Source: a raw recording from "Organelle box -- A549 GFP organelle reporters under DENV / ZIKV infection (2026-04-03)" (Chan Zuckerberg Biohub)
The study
Live human A549 lung adenocarcinoma cells, each well carrying one GFP-tagged organelle marker, were imaged in 3D every 6 h on a spinning-disk confocal: uninfected (two wells), Dengue-infected or Zika-infected.

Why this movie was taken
It is one of 9 fields from the Zika well (D3) with this marker, in a collection that also has 9 Dengue fields (C3) and 17 uninfected fields (A3, B3). It was not chosen for what it shows and may be uneventful. Left: GFP-tagged PNPLA2, a lipid droplet marker, as the archive's maximum projection, which may not span the whole cell depth; gamma 0.7, fixed contrast, brightest parts can saturate. Right: label-free phase of the same field, one plane, reconstructed from brightfield. 0.352 µm per pixel. Only 4 frames, at 0, 6, 12 and 18 h after the first; filming began a few hours after virus was added, dose not given. No channel reports which cells are infected. Cells can move, divide or detach unseen between frames. Bleaching, drift and focus were not corrected. Fields of one well may overlap and are not independent replicates.
Question the movie can be used to ask: in a well given Zika virus, do the PNPLA2-GFP signal and the number, shape or arrangement of the cells change over 18 h, or stay the same?

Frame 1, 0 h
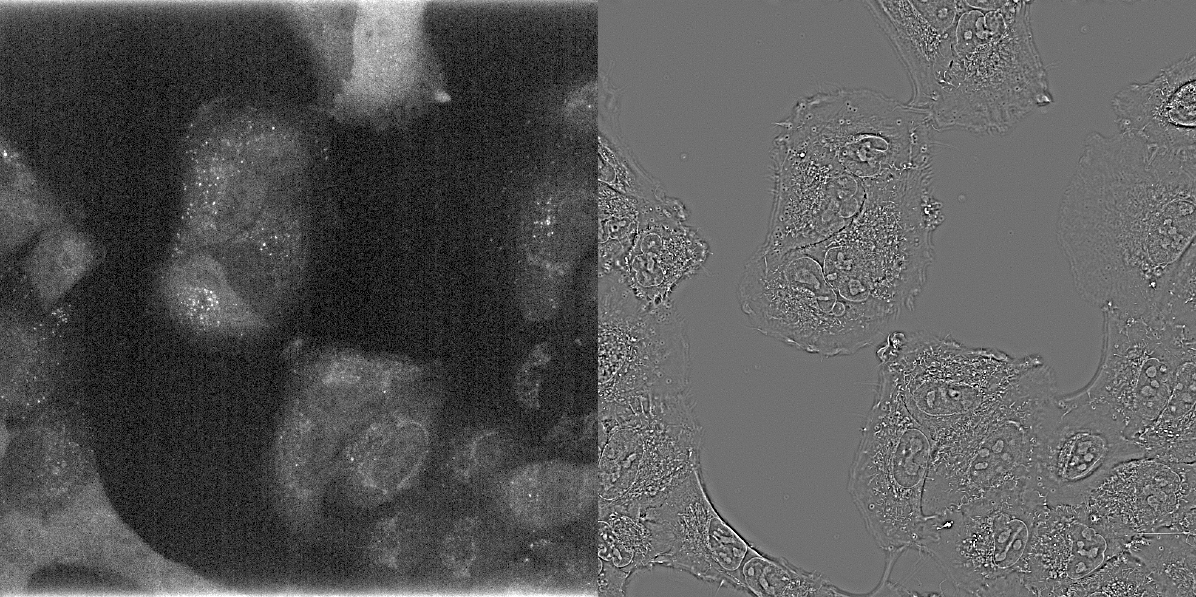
These A549 cells, an epithelial line from lung adenocarcinoma, carry GFP-tagged PNPLA2 (ATGL), the lipase that cuts the first fatty acid from stored triglyceride. In other work, PNPLA2 moves between the cytosol, ER and lipid droplet surface, and its activator CGI-58 and inhibitor G0S2 (PMC3198459) set how fast droplets are consumed. Zika builds its replication sites from ER membrane, where droplets also form. Zika lowered droplet number in Huh-7 hepatoma cells (PMC7381349) but caused droplets to accumulate in neural cells (PMC9992922). The experiment asks whether PNPLA2 distribution or the cells themselves change as infection could proceed.

For now the cells look well attached, growing as islands with thin spread margins beside open substrate, and phase shows intact nuclei with distinct nucleoli. PNPLA2 is partly diffuse and partly in small puncta, probably droplets, scattered through a four-cell island that touches the cell above it only at one corner, and clustered near the nucleus in its lowest cell. A cell in the island below shows a perinuclear rim, and a dim cell further right carries a one-sided perinuclear crescent; both are perhaps ER pools or small droplets. Marker level differs widely between neighbours, with one very bright cell at the upper edge, probably from uneven expression or cell thickness. Widespread rounding or detachment is absent, but this cannot tell us which cells are infected.

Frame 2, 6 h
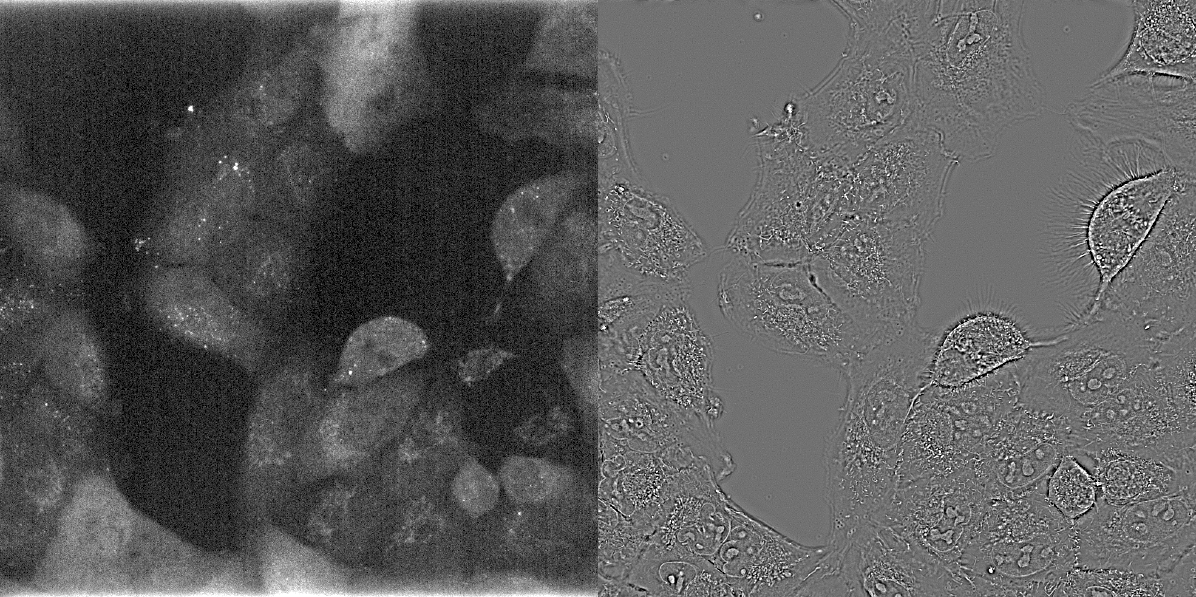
The cells keep remodelling their contacts, and a few now pull in their margins. The four-cell island, which touched the cell above only at a corner, now has a broad border with it, and its thin lamella has joined the island below, so migration and spreading are closing some of the open substrate. Two cells bordering the right-hand gap have become compact and thick-edged, with many fine fibres fanning onto bare substrate and drawn-out tethers at their ends. These look like retraction fibres, left where adhesions held while the cell body shrank back; one occupies roughly where a broad, thin lamella lay at 0 h. A third compact, polygonal cell sits inside the lower-right sheet. The tapered, half-moon shapes fit contraction or migration better than a mitotic sphere, though division, stress or early virus damage cannot be excluded, and most neighbours remain flat with intact nuclei.

PNPLA2 puncta persist in the island's lowest cell but look dimmer and spread along the cell; elsewhere in the island they seem fewer and more clustered. Droplet turnover, lipase redistribution or focus could explain this. The compact cells' somewhat stronger diffuse signal probably reflects thickness rather than more PNPLA2.

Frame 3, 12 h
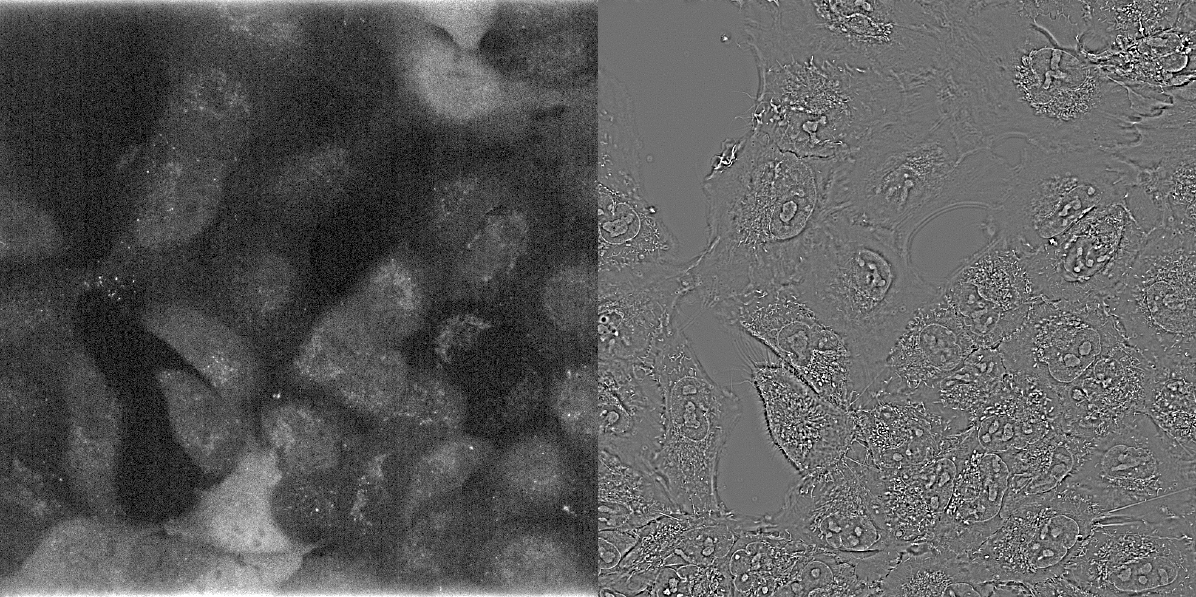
Most of the contracted cells seem to have re-spread, and the sheet has nearly sealed the right-hand gap. Thin lamellae now cross it, leaving a small oval opening with a smooth, curved rim. Where each compact, fibre-edged cell stood, a pair of cells with intact nuclei now lies: the lower pair is flat, while one member of the upper pair is still thick-edged and overlaps its partner. Division followed by re-spreading is plausible, though unseen. The lower pair's PNPLA2 level does not settle it, because a cell touching the pair is about as bright, and migration could also bring such cells together. This weakens early virus damage as the reason for the 6 h retraction. Another cell is now compact and spiky-edged beside the narrowing left gap, and a thick-edged compact cell has appeared at the upper right corner, so contraction keeps starting in new places.

The upper island's bright PNPLA2 puncta are fewer, leaving mostly diffuse signal with fine grains over the cell bodies. A tight cluster of bright puncta persists at the margin facing the left gap, and the island's lowest cell keeps a smaller perinuclear cluster. One dim cell carries a perinuclear crescent, in the same part of the sheet as at 0 h, so this is a standing arrangement rather than a new response. Droplet consumption, lipase release, focus or bleaching could explain the fewer puncta; nothing ties it to Zika.

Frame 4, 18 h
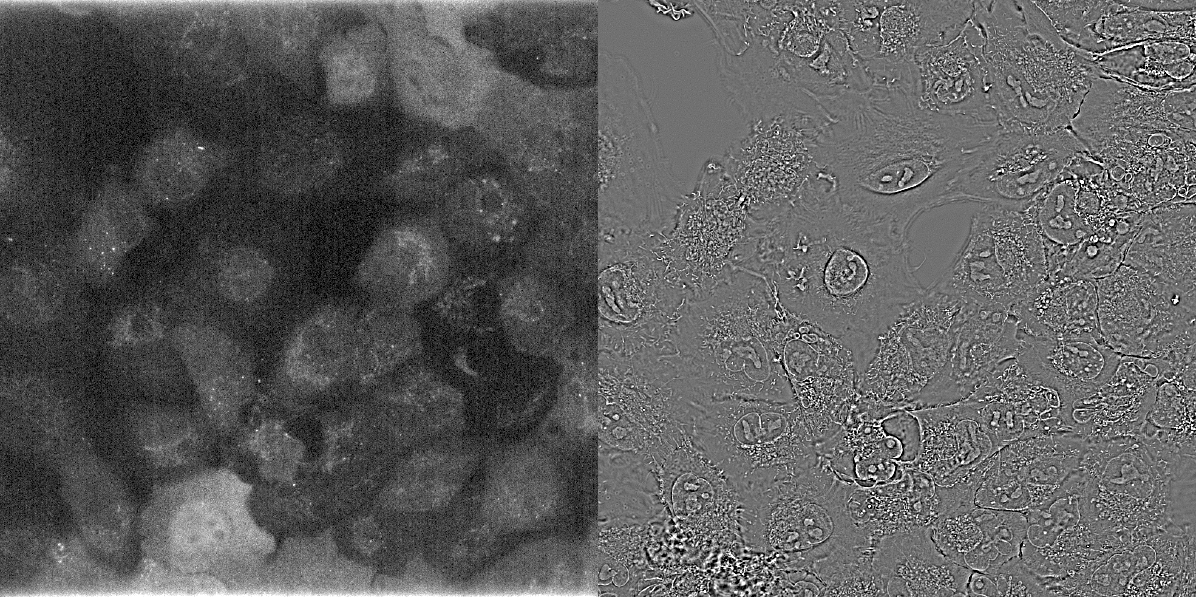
The sheet keeps closing by migration and spreading: flat cells now cover the left gap, and where the spiky cell stood lies a spread cell with an intact nucleus, again suggesting reversible retraction. Cells also look more crowded, though division and immigration cannot be separated.

New contraction now occurs inside the closed sheet. Where a flat cell with a normal nucleus lay at 12 h, just below the old gap, a compact cell sits among thick-edged round bodies. These bodies hold nucleolus-like spots, so they are probably nuclei or small cells rather than vacuoles. The large clear space beside them, about 13 by 17 µm, has as little PNPLA2 as bare substrate, so it is probably a gap opened as the cell shrank from its neighbours, though a fluid vacuole is possible. The compact cell at the upper right corner persists beside a similar clear space. Several right-hand cells also contain thin-rimmed round compartments, about 5–6 µm across, not seen there at 12 h. Zika causes ER-derived vacuoles in some other cells (reviewed in PMC6971992), but endosomes, blebs or ordinary stress could look similar. A dense, dark-textured patch at the lower left may be a rounded or dying cell out of focus.

PNPLA2 remains cell-specific. In one right-hand cell a ring of bright puncta surrounds not the nucleus but a round, organelle-rich zone about 9 µm across that indents it, and several neighbours carry crescents in the same juxtanuclear position. Most cells survive, and without an infection marker none of this can be assigned to Zika in any one cell.

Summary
PNPLA2 (ATGL) starts triglyceride breakdown and, in other work, moves between cytosol, ER and droplet surface, so its distribution reflects both droplet stores and lipase recruitment. At 0 h the A549 cells formed islands barely touching one another, with PNPLA2 partly diffuse and partly in puncta, most striking in one four-cell island. By 6 h that island had joined its neighbours above and below, while a few cells became compact and left probable retraction fibres. By 12 h pairs of cells with intact nuclei lay where two of these had stood. Another cell had become compact, and by 18 h a spread cell lay there too. Open substrate fell from about a third of the field to well under a tenth, probably by spreading, migration and division together. The island's bright puncta declined gradually, with a marginal cluster still bright at 12 h. One-sided perinuclear PNPLA2 crescents were present from 0 h and were seen in several cells at 18 h. At 18 h one cell held a ring of bright puncta around a juxtanuclear zone, a compact cell had shrunk within the sheet, and several right-hand cells held thin-rimmed round compartments. Most cells stayed attached, with intact nuclei.

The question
Partly answered. The cells became more crowded and closed most gaps, but gaps also closed over 18 h in three uninfected fields with the same marker, so this is ordinary growth and spreading. Isolated retraction at gap edges occurs in uninfected fields too. PNPLA2 showed no field-wide loss: detected bright puncta fell from about 147 to 113, and they also fell in the three uninfected fields (215 to 184, 215 to 138 and 196 to 147). The decline is therefore not specific to the Zika well and could include bleaching or focus. The late contraction inside the sheet is different. Two other fields of this Zika well each show several shrunken cells bordered by clear spaces at 18 h, while the three uninfected fields show at most one contracted cell each. This fits a virus-related effect, but these are counts by eye from a few fields of one Zika well, infection is unmarked, and well-to-well differences could produce it.

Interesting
1. At 18 h a ring of PNPLA2 puncta encloses a round, organelle-rich zone that indents the nucleus, and other cells carry crescents in the same place. In A549 cells, Zika replication vesicles and ER gather on one side of the nucleus, in about 80% of infected cells by 24 h (PMC13288479), so droplets or ER might collect around such a zone. Confidence is low, because crescents are present at 0 h and in uninfected cells, where they may simply mark the normal ER and centrosome region. Zika NS3 or double-stranded RNA staining with a neutral-lipid dye would decide.

2. The compact, fibre-edged cells at 6 h gave way to pairs of cells by 12 h. Their tapered shapes favour transient contraction over mitotic rounding, but division is possible and the marker level does not identify sister cells. Similar compact cells occur in uninfected fields, so Zika is not needed to explain them. Imaging every 10 minutes with a DNA label would decide.

3. The compact cell at 18 h borders a clear space as poor in PNPLA2 as bare substrate, like the spaces around shrunken cells elsewhere in this well. A gap left by contraction is more likely than a giant vacuole, with moderate confidence. The thin-rimmed compartments in right-hand cells are better candidates for vacuoles. Wild-type A549 kept their confluency through 6 days of low-dose Zika in another study (PMC7349056), so widespread death would not be expected this early. Viral NS3 staining with ER, membrane and death markers, in replicate infected and uninfected wells, would test this.

